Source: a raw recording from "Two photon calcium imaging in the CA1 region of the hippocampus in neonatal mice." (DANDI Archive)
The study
The authors image hippocampal area CA1 by two-photon microscopy in unanaesthetised, head-fixed mouse pups 5 to 12 days old, in most sessions recording spontaneous movements too, to ask how pyramidal cell and interneuron activity relates to the pup's own movements and whether this changes with age.

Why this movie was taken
It is one of many spontaneous-activity recordings across pups and ages, not chosen for what it shows, so it may be uneventful. Wild-type (SWISS) pup, postnatal day 9, CA1 pyramidal layer. GCaMP6s (AAV1, synapsin promoter, injected into the ventricle at P0) is expressed in pyramidal cells and interneurons; brightening reports calcium rises. No marker separates the two cell types. One grey panel, 370 x 364 pixels, nominally 1 µm per pixel after 2x enlargement. The clip covers 0-59.43 s in 169 frames, about 0.35 s apart, each averaging 3 raw frames (8.48 Hz). Motion-corrected by the authors, edges trimmed, lightly smoothed, fixed contrast (gamma 0.8); bleaching uncorrected. Movements can shift the focal plane. No stimulus. Logged behaviour: long movements 0.0-5.4 and 18.7-46.9 s; twitches 7.8, 11.6, 16.0 and 52.8 s; unclassified movement 59.0 s.

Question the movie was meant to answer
Does fluorescence in CA1 cells change over the minute, where and when, and does any change bear a relation to the logged movements?

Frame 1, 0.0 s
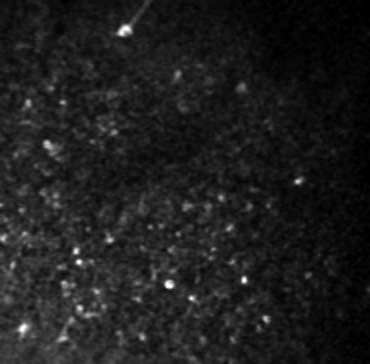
This is the CA1 pyramidal layer of an awake nine-day-old pup, where pyramidal cells lie packed among sparser interneurons that control their firing. When these neurons fire, calcium enters through voltage-gated channels and GCaMP6s brightens, then fades over a second or more, so each signal outlasts the spikes behind it. In newborn rodents, twitches and movements send sensory feedback to the hippocampus and often trigger CA1 bursts. Around this age that coupling is known to change as perisomatic inhibition matures, so the recording asks whether cells brighten, stay quiet or dim around the pup's own movements.

The clip opens inside a logged long movement, yet the network shows no widespread activation: most of the layer is dim, with scattered bright, compact somata and small puncta, more of them in the densely labelled lower-left half. One bright cell near the upper edge sends out a straight process, probably a dendrite; it could be an interneuron, but shape alone cannot settle that. A single frame cannot separate firing from strong indicator expression or high resting calcium, so these bright cells are only candidates for activity. The darker right side may reflect weaker labelling or tissue outside the focal plane rather than silent neurons.

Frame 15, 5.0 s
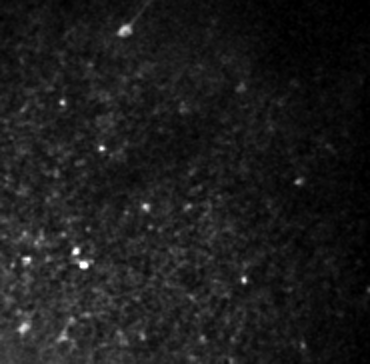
While the pup keeps moving, CA1 neurons fire sparsely and at different times rather than in one population burst. A compact soma in the lower centre that was bright at the start fades over about 2-3 s and is gone by 5.0 s, so it was probably finishing a calcium transient begun before or at the clip's start. Three cells on the left light up in turn, at about 1.1, 1.4 and 2.1 s, each within a frame or two, then decline over about 2-3 s at GCaMP6s-like speed. The second lies beside the persistently bright soma; it dims, and a signal there brightens again by 4.2 s, slightly displaced, so it may come from a neighbour. Two further cells appear at 4.2 and 4.6 s.

The first of these onsets need caution: at 1.4-1.8 s the upper cell with the process dims as ring-shaped somata come into view, suggesting a brief focal shift. The staggered onsets, and the slow fading after that cell recovers, favour real calcium signals, at least in part. With no rest yet for comparison, the movement cannot be called their cause.

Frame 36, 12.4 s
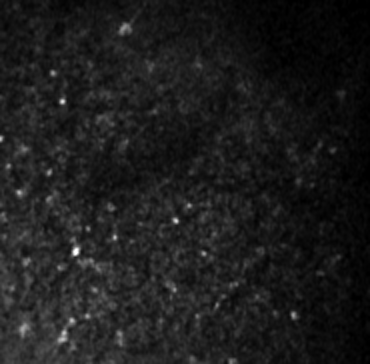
As the long movement ends at 5.4 s, CA1 keeps firing sparsely, with no population burst in the pause that follows. Two neighbouring cells at the lower edge light up one after the other: one around 5.3 s, as the movement ends, and the brighter one between 5.7 and 6.0 s. Both fall by half by about 8 s and are nearly gone by 9.5 s, a fast rise and slower decay consistent with calcium transients. The lower cell of the persistently bright pair also decays over about 3 s, so its brightness was partly activity; its partner stays bright.

At least four left-side cells then brighten between 8.1 and 8.8 s, 0.3-1.0 s after the 7.8 s twitch, among a scatter of fainter spots; they are fading by 11.3 s. Sensory feedback could have recruited them, since in anaesthetised five- to six-day-old rats limb stimulation evokes hippocampal sharp waves after about 0.2 s (PMC10217913), but one coincidence cannot exclude chance.

Around the 11.6 s twitch the evidence is weaker. Some left-side cells are already brighter at 11.3 s, while several small spots and short processes appear by 12.4 s. The upper cell is now dimmer and ring-like, so a focal shift may explain part of this.

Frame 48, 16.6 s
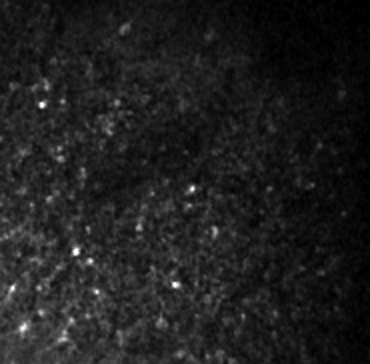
CA1 recruits a loose group of neurons between about 12.7 and 13.8 s, the most widely spread set of onsets since the movement ended, yet still a small minority of the layer. A lower-left soma and a left-side one brighten first, a second left-side soma and an upper-left cluster by 13.1 s, and a cell on the dim right by 13.4-13.8 s. The persistently bright cell and its close neighbour also strengthen. Most then fade over 1-3 s at differing rates, which favours calcium transients over a focal shift alone; the right-side cell shows that this area is not simply unlabelled or silent. These onsets come about 1-2 s after the 11.6 s twitch, late for direct sensory feedback, so the network may be firing spontaneously.

A thin process, probably a dendrite, becomes visible from 14.5 s beside the bright cell; its parent is unclear.

Around the 16.0 s twitch, several scattered cells brighten by 16.6 s, two clearly new since 15.9 s. Others had started by 15.9 s, so the twitch cannot explain them all.

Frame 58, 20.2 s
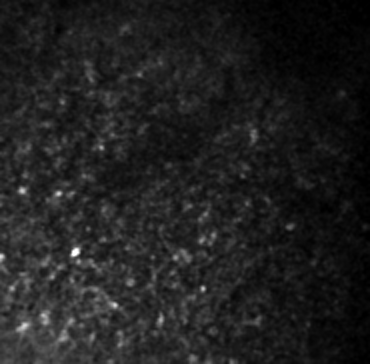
CA1 lets one set of transients decay, passes through a quiet moment, then brightens broadly after the second long movement begins at 18.7 s. Most somata bright around the 16.0 s twitch, including those in the upper left and lower centre, fade at differing rates over about 1-3 s, as expected for calcium clearing after brief firing. A few signals start as late as 17.3 s, among them a close pair on the left and an elongated one in the centre, so firing did not stop with the twitch. By 18.4 s, just before movement, few cells are bright.

From 19.1 s, 0.4 s into the movement, the diffuse fluorescence between the somata climbs across nearly the whole field, by about a quarter at 20.2 s, the fastest general rise so far. A left-side soma, one at the left margin and one low in the centre also brighten sharply at 19.5 s; others follow by 20.2 s. Many dendrites and axons, or cells out of focus, may be gaining calcium together, perhaps under sensory feedback, although few somata join. Ring-shaped somata and fine processes also emerge, so focus may contribute, but the upper cell stays equally dim and the persistently bright cell stays bright, which argues against a large shift.

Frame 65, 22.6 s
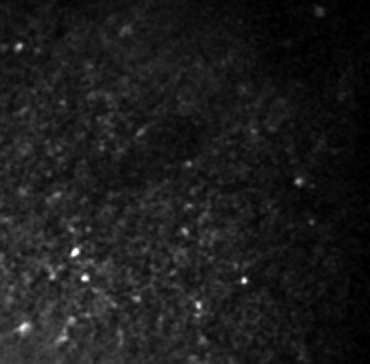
CA1 hands activity from one small set of neurons to another as the long movement continues, with onsets spread over about 2 s rather than locked to its start. The left-side cells and the low-centre soma that lit up early in the movement fade over 1-2 s, and a right-side cell flares at 20.5 s and is nearly gone by 21.9 s.

Meanwhile two right-side cells appear at 21.2 s; one fades and the other stays bright. By 21.6 s a soma below the persistently bright cell rises sharply, and by 21.9 s one low in the centre follows. Upper-left and right-side cells strengthen later, by 22.6 s. Fast rises at fixed positions and differing decays favour calcium transients, probably from brief firing in individual cells.

The field-wide glow between somata peaks at 20.5 s, 1.8 s into the movement, and has nearly gone by 22.6 s although the movement continues. Such a rise and fall would fit a brief, shared calcium signal at movement onset. Ring-shaped somata and fine processes recede with it, so a focal contribution cannot be excluded and the late top-right onset is less certain. Sparse somatic firing also occurred between movements, so only the diffuse signal stands out.

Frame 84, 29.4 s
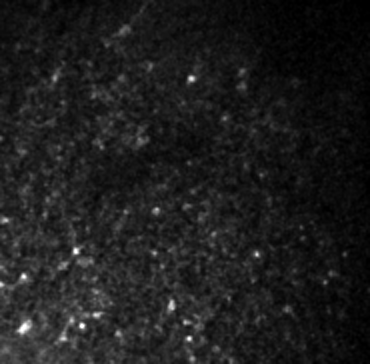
CA1 keeps firing sparsely through the sustained movement, passing activity between small, changing sets of neurons. The cell below the persistently bright one weakens by 23.7 s and flickers up again near 24.8 s, while a soma just above that bright cell flares and then fades over 1-3 s. By 24.8 s, about 6 s into movement, several cells along the left edge, one in the centre and one at lower right are bright. Most left-edge signals are gone by 26.2 s, whereas the central cell fades over about 3 s. These differing decays fit separate calcium transients, probably reflecting different spike counts or calcium buffering.

Further cells rise one after another: one right of centre by 26.2 s, one at the lower edge by 27.2 s, and one high in the centre that rises weakly at 27.6 s, peaks sharply at 28.7 s and is already declining by 29.4 s. Continuous movement thus coincides with staggered recruitment, without a visible population burst or general silencing.

About ten scattered sites brighten within 28.7-29.0 s, but the upper cell's process emerges at the same moment and the persistently bright soma looks smaller by 29.4 s with a fine process above it. The focal plane has probably shifted, so this cluster of onsets and the spots newly bright at 29.4 s remain doubtful.

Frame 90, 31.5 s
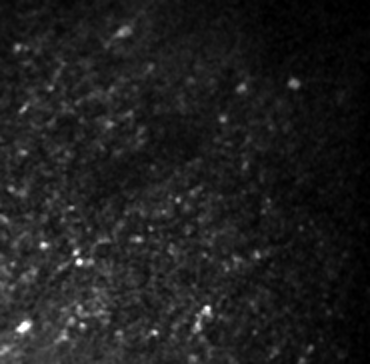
CA1 lets the cells active near 29.4 s recover while a few others fire one after another, so sparse turnover continues about 11-13 s into the movement. The high-centre soma drops quickly by 29.7 s and is nearly gone by 31.1 s. A central cell and one low in the centre fade over about 1 s, as after brief firing.

A soma touching the persistently bright one from below jumps between 30.4 and 30.8 s and stays bright. It lies much closer than the cell that rose at 21.6 s, so a different neuron has been recruited. Its bright neighbour hardly changes during that jump, which is hard to explain by focus alone, but then dims by about a quarter by 31.5 s. A round soma at upper right brightens more gradually from 30.1 to 31.5 s, perhaps through repeated spikes. A left-side cell joins by 31.1 s.

The upper cell's process vanishes at 30.1 s, returns, then weakens by 31.5 s as fine processes emerge elsewhere. The focal plane is probably wavering with movement, so the low-centre flare at 31.5 s remains uncertain.

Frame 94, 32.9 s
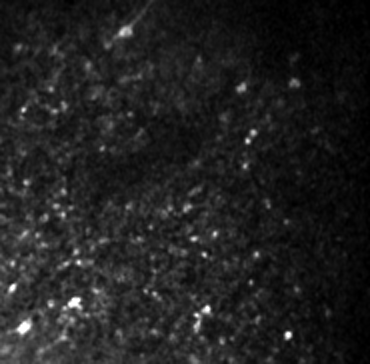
CA1 recruits more scattered neurons about 13-14 s into the movement, with onsets coming more densely than before, while earlier activity subsides. The sharpest is in the lower left, where a compact, irregular signal appears between 32.2 and 32.5 s and is still bright at 32.9 s. It may include more than one adjoining cell. A lower-right soma rises by 32.2 s and strengthens, and a left-margin cell follows by 32.9 s. Two close neighbours on the right also brighten, one from 31.8 s and the other later, so recruitment remains staggered.

Meanwhile several left-side cells and the round upper-right soma fade over about 1 s, as expected when calcium is cleared after brief firing. The low-centre signal I doubted at 31.5 s has persisted despite wavering focus, making a calcium rise more likely.

The persistently bright soma falls to about half of its 29.4 s level by 32.2 s, while the upper cell nearly doubles and its process sharpens. Such opposite changes are what a shift in imaging depth would produce, so part of the denser recruitment, and especially the many tiny spots at 32.9 s, may be structures coming into focus rather than newly firing cells.

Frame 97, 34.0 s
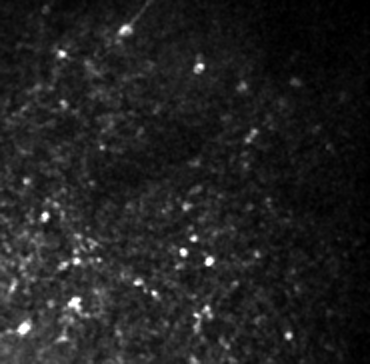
CA1 steps up its turnover about 15 s into the movement, recruiting some seven scattered cells within roughly a second, though still a small minority. A left-side soma and one below centre jump by 33.3 s. Cells in the upper left, high centre and just right of the lower centre are bright by 33.6 s, and two more central ones follow by 34.0 s. These staggered, steep rises at separate sites suggest brief bursts in individual neurons, perhaps under a shared rise in excitatory drive, rather than one synchronous network event. The movement began too long before for its onset to be the trigger.

The high-centre cell sits more than a soma's width from the one that flared at 28.7 s, which stays quiet, so this is a neighbour rather than a repeat. Meanwhile the left-margin cell, the lower-right soma and the right-hand pair decay, as calcium is probably being cleared. The irregular lower-left signal persists, suggesting continued firing or slow clearance.

Many of the tiny spots seen at 32.9 s recede while the upper soma stays bright, supporting a focal contribution to those spots.

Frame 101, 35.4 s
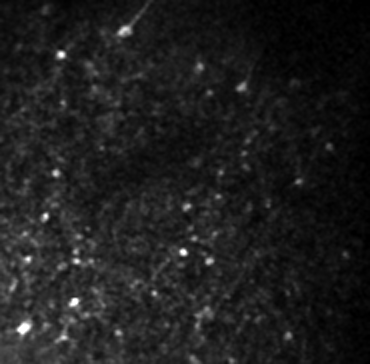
CA1 moves from the brief rise in recruitment at about 33-34 s into a phase dominated by recovery, although the pup is still moving. The high-centre cell and two of the close central group fade over about 1 s. In the lower-centre pair, one signal is nearly gone by 35.0 s while its neighbour declines more slowly. The third central cell stays bright and the upper-left soma barely changes, so these neurons have probably fired again or clear calcium more slowly.

The irregular lower-left signal shrinks to one compact soma by 35.0 s, which supports the earlier suggestion that it included an adjoining cell or process.

A few new cells take over. One at far right flares at 34.7 s and then weakens, two others on the right rise from 35.0 s, and two left-side somata jump at 35.4 s.

The upper cell and its process dim at 34.7 s and recover, suggesting a brief focal shift. The process now visible on an upper-right cell, probably a dendrite, may likewise reflect focus rather than firing.

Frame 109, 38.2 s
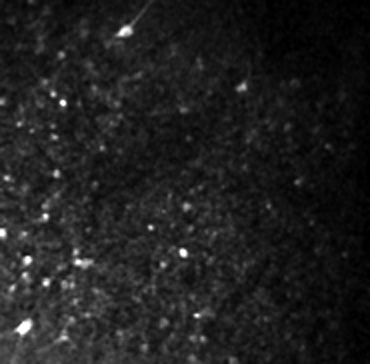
CA1 shifts its sparse firing toward the left side about 17-19 s into the movement, while most of the right-hand cells recover. The right-hand somata that had just lit up weaken by 36.4-36.8 s. The compact lower-left soma falls from its plateau to about a third between 35.4 and 38.2 s; its several bright seconds could reflect repeated firing or slow calcium clearance.

New onsets are staggered: two neighbouring upper-left somata by 36.4 s, one of them soon fading; a left-side cell in a close cluster at 36.8 s; another below it that rises from 37.1 to 37.9 s; and one left of centre by 37.9 s. The lasting upper-left soma is the one that lit up after the 7.8 s twitch, so it is firing again, now far from any movement onset. A left-side soma already active at 35.4 s strengthens and stays bright.

By 38.2 s several more left-side spots have appeared within about 0.3 s, and a second cell in the cluster, the one that jumped at 30.8 s, has brightened again. This could be a small, local co-activation, but denser labelling there makes activity easier to detect. Fine processes around the large lower-left soma also emerge, so a focal shift may contribute.

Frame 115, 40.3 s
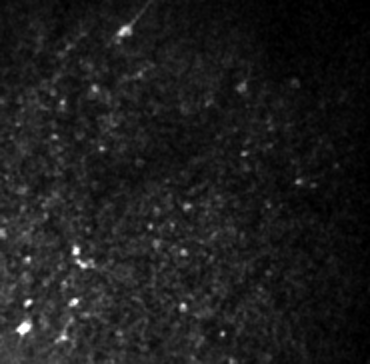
CA1 lets the left-side group that lit up near 38.2 s recover while a few other neurons fire one after another, still without a population burst about 20-22 s into the movement. Several of those left-side spots fade over about 1-2 s, as does the bright central soma. This steady decay favours calcium clearance over a focal shift alone, so the small local co-activation looks somewhat more likely.

Two compact lower-left somata take over. One, the soma that had been bright from 32.5 s and then decayed, lights up again from 38.9 to 39.6 s; the other, just above the large bright soma, jumps by 39.6 s. Both then decline slowly, probably after brief bursts. In the close left-side cluster, the lower signal strengthens at 38.6 s and then weakens, while its upper member, the persistently bright soma dimmed since about 32 s, recovers and peaks by 40.3 s, so these cells are not firing as one unit. A right-of-centre cell flares at 39.3 s and is gone by 40.3 s.

The upper cell dims around 39.3-39.6 s and partly recovers as beaded processes appear nearby. Focus is probably wavering, leaving the small right-side onsets at 40.3 s uncertain.

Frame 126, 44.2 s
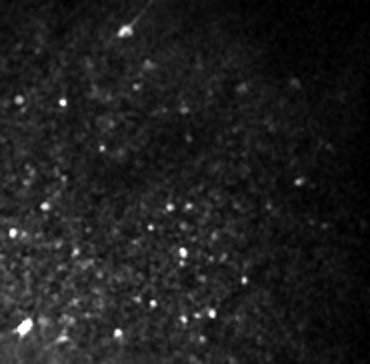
CA1 passes through a quiet spell, then recruits ten or more clearly bright neurons and a number of fainter ones within about 2 s, its densest wave since 31-34 s but still a small minority. Until about 42.5 s recovery dominates: the lower-left pair and the lower member of the close left-side cluster fade, the persistently bright upper member holds until about 43 s, and one right-side cell peaks near 41-41.7 s and weakens.

A left-side soma then jumps from faint to bright by 42.8 s. Upper-left, lower-edge and lower-centre somata follow by 43.5 s, and cells at the left margin, in the centre and low in the centre by 44.2 s. This staggering suggests brief bursts under a shared rise in excitatory drive, probably network-generated or from ongoing sensory feedback. The movement began over 24 s earlier, so its onset is not the trigger.

Streaking at 43.5 s suggests tissue motion, but the upper cell and the large lower-left soma barely change, and several onsets persist, which favours real calcium rises.

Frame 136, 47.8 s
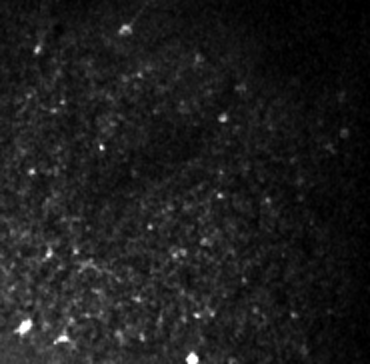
CA1 keeps recruiting cells until about 46 s, then lets the wave subside during the movement's last second. The left-margin, left-side and upper-left somata fade over about 1-2 s, whereas the brightest central cell holds until about 46.0 s. These differing decays fit calcium clearance after firing bouts of different length.

Onsets continue at 44.6-45.6 s across the left and lower centre. A far-right cell appears by 45.3 s, and an upper-left soma and one right of the upper centre light up by 46.0 s, then weaken at different rates. The movement ends at 46.9 s without a burst or abrupt silencing. Within about half a second, by 47.4 s, a lower-edge soma jumps from faint to very bright. It is the same neuron that jumped by 6.0 s, 0.6 s after the first long movement ended. Two coincidences in one cell may be chance, but it could be released when movement stops. A left-side soma also rises by 47.8 s.

A branched, probably dendritic process emerges by 46.7 s as the upper soma becomes dimmer and ring-like. A focal shift probably explains this and may exaggerate some late fading.

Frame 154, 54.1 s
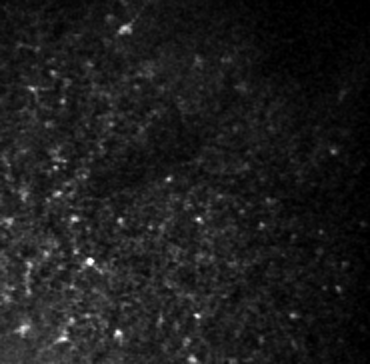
CA1 stays sparsely active in the rest after movement, then recruits a wider scatter of cells around and after the 52.8 s twitch. The lower-edge soma stays very bright until about 52 s, then falls by half by about 54 s, probably after a strong burst or sustained firing. The large lower-left soma loses about half its brightness by 53 s; the upper cell falls by over a third by 49.9 s and changes little afterwards. Fine texture also returns toward that of the earlier rest, so the tissue has probably settled to another depth, and this shared dimming need not mean less firing. Others fire separately: a left-margin cell is bright by 50.9 s and one on the right by 52.0 s.

A left-side soma and one near the lower edge brighten by 52.4 s, just before the twitch, so it cannot have triggered them. By 54.1 s a compact signal at the base of the branched process, possibly its parent soma, is bright, joined by several left-side and central cells. Sensory feedback could contribute, but this later group is delayed, as after the 11.6 s twitch. Fine processes emerging on the left suggest a focal shift, leaving the fainter spots there doubtful.

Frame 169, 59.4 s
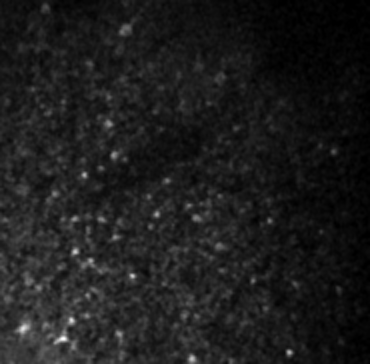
CA1 recruits a further scattered group 1.3-2.4 s after the 52.8 s twitch, then mostly recovers. Between 54.1 and 55.2 s, somata in the upper left, on the left, in the upper centre and at lower right jump in brightness, and a left-side soma already lit brightens further. The upper-centre cell fades within about 1.5 s, the upper-left and lower-right ones over 2-3 s, and the brightest left-side soma stays strong until about 56.6 s, probably after more spikes. Such late onsets fit network-generated firing better than direct sensory feedback. Three more cells light up by 57.7 s, when no movement is logged.

After the 59.0 s movement, several small spots appear by 59.4 s, but the upper cell is dimmer and ring-like, so focus may contribute; one left-of-centre cell was already bright at 58.7 s. Over the minute, CA1 fired sparsely and asynchronously during both movement and rest. Onsets were about 1.6 times as frequent during logged movement, and the second long movement began with a field-wide brightening, but twitches brought no consistent response.

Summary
In CA1, pyramidal cells and the interneurons that restrain them share excitatory input and sensory feedback from movement. Firing lets calcium in, and GCaMP6s reports it with a fast rise and slower decay. In this nine-day-old pup, small, changing sets of neurons lit up and faded, mostly over about 1-3 s, without a population burst. This continued during the first movement (0-5.4 s), the rest that followed (with a looser group at 12.7-13.8 s) and the long movement (18.7-46.9 s). That movement began with a diffuse brightening across nearly the whole field, peaking at 20.5 s and largely gone by 22.6 s. Within it, recruitment was densest at 31-34 s, partly through changing focus, and rose again at 42.4-45.6 s. After movement ended, firing stayed sparse until more cells joined at 54.1-55.2 s, after the 52.8 s twitch. Excitation evidently reached scattered cells at different times. Inhibition may have kept firing sparse, but the movie does not measure it. The imaging depth probably drifted, lying at one level early and through much of the second half of the long movement and at another in rest, so slow dimming of the upper and large lower-left cells need not mean less firing.

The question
Partly answered. Fluorescence clearly changes in individual CA1 cells: comparing 0.0, 20.2, 32.9, 40.3 and 59.4 s shows different bright somata, mostly on the more densely labelled left and lower side. A relation to movement is suggested, not shown. Bright onsets were about 1.6 times as frequent per second during logged movement as in rest, whether the upper cell was bright or dim, but shifting the movement log in time gives a borderline result, and recordings from this pup and others of similar or slightly older age gave ratios of only 0.9-1.3. The steepest field-wide rise of the minute began within half a second of long-movement onset at 18.7 s; in another clip from this pup it followed one long movement but not another. The densest firing came 12-27 s into movement, and its end brought neither burst nor silence. Onsets after the four twitches were no more frequent than at shifted times; two somata near the 52.8 s twitch preceded it. Few events cannot exclude weak coupling.

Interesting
1. Diffuse fluorescence rose by about a third between 18.4 and 20.5 s, at long-movement onset, while few somata joined and the upper cell stayed equally dim. Dendrites and axons may receive movement-related input that few somata turn into firing. The rise is sure, its origin is not; imaging a calcium-insensitive red label alongside GCaMP6s would separate it from tissue motion.

2. Some neurons lit up repeatedly. The lower-edge soma jumped by 6.0 s and again by 47.4 s, each time within about 0.6 s of a long movement ending; an upper-left soma fired near 8.5, 36.5 and 43.5 s. Repetition is fairly sure; the link to movement ending rests on two events picked afterwards, so confidence is low. Averages aligned to movement ends, with an interneuron marker, would test it.

3. Signal duration varied widely: many somata faded within 1-3 s, but the lower-edge soma stayed at the display limit from 47.4 until about 52 s, and for only about 1.5 s at its first event. One cell giving both short and long signals points to different spike numbers rather than fixed buffering alone; simultaneous cell-attached recording and imaging would test this.

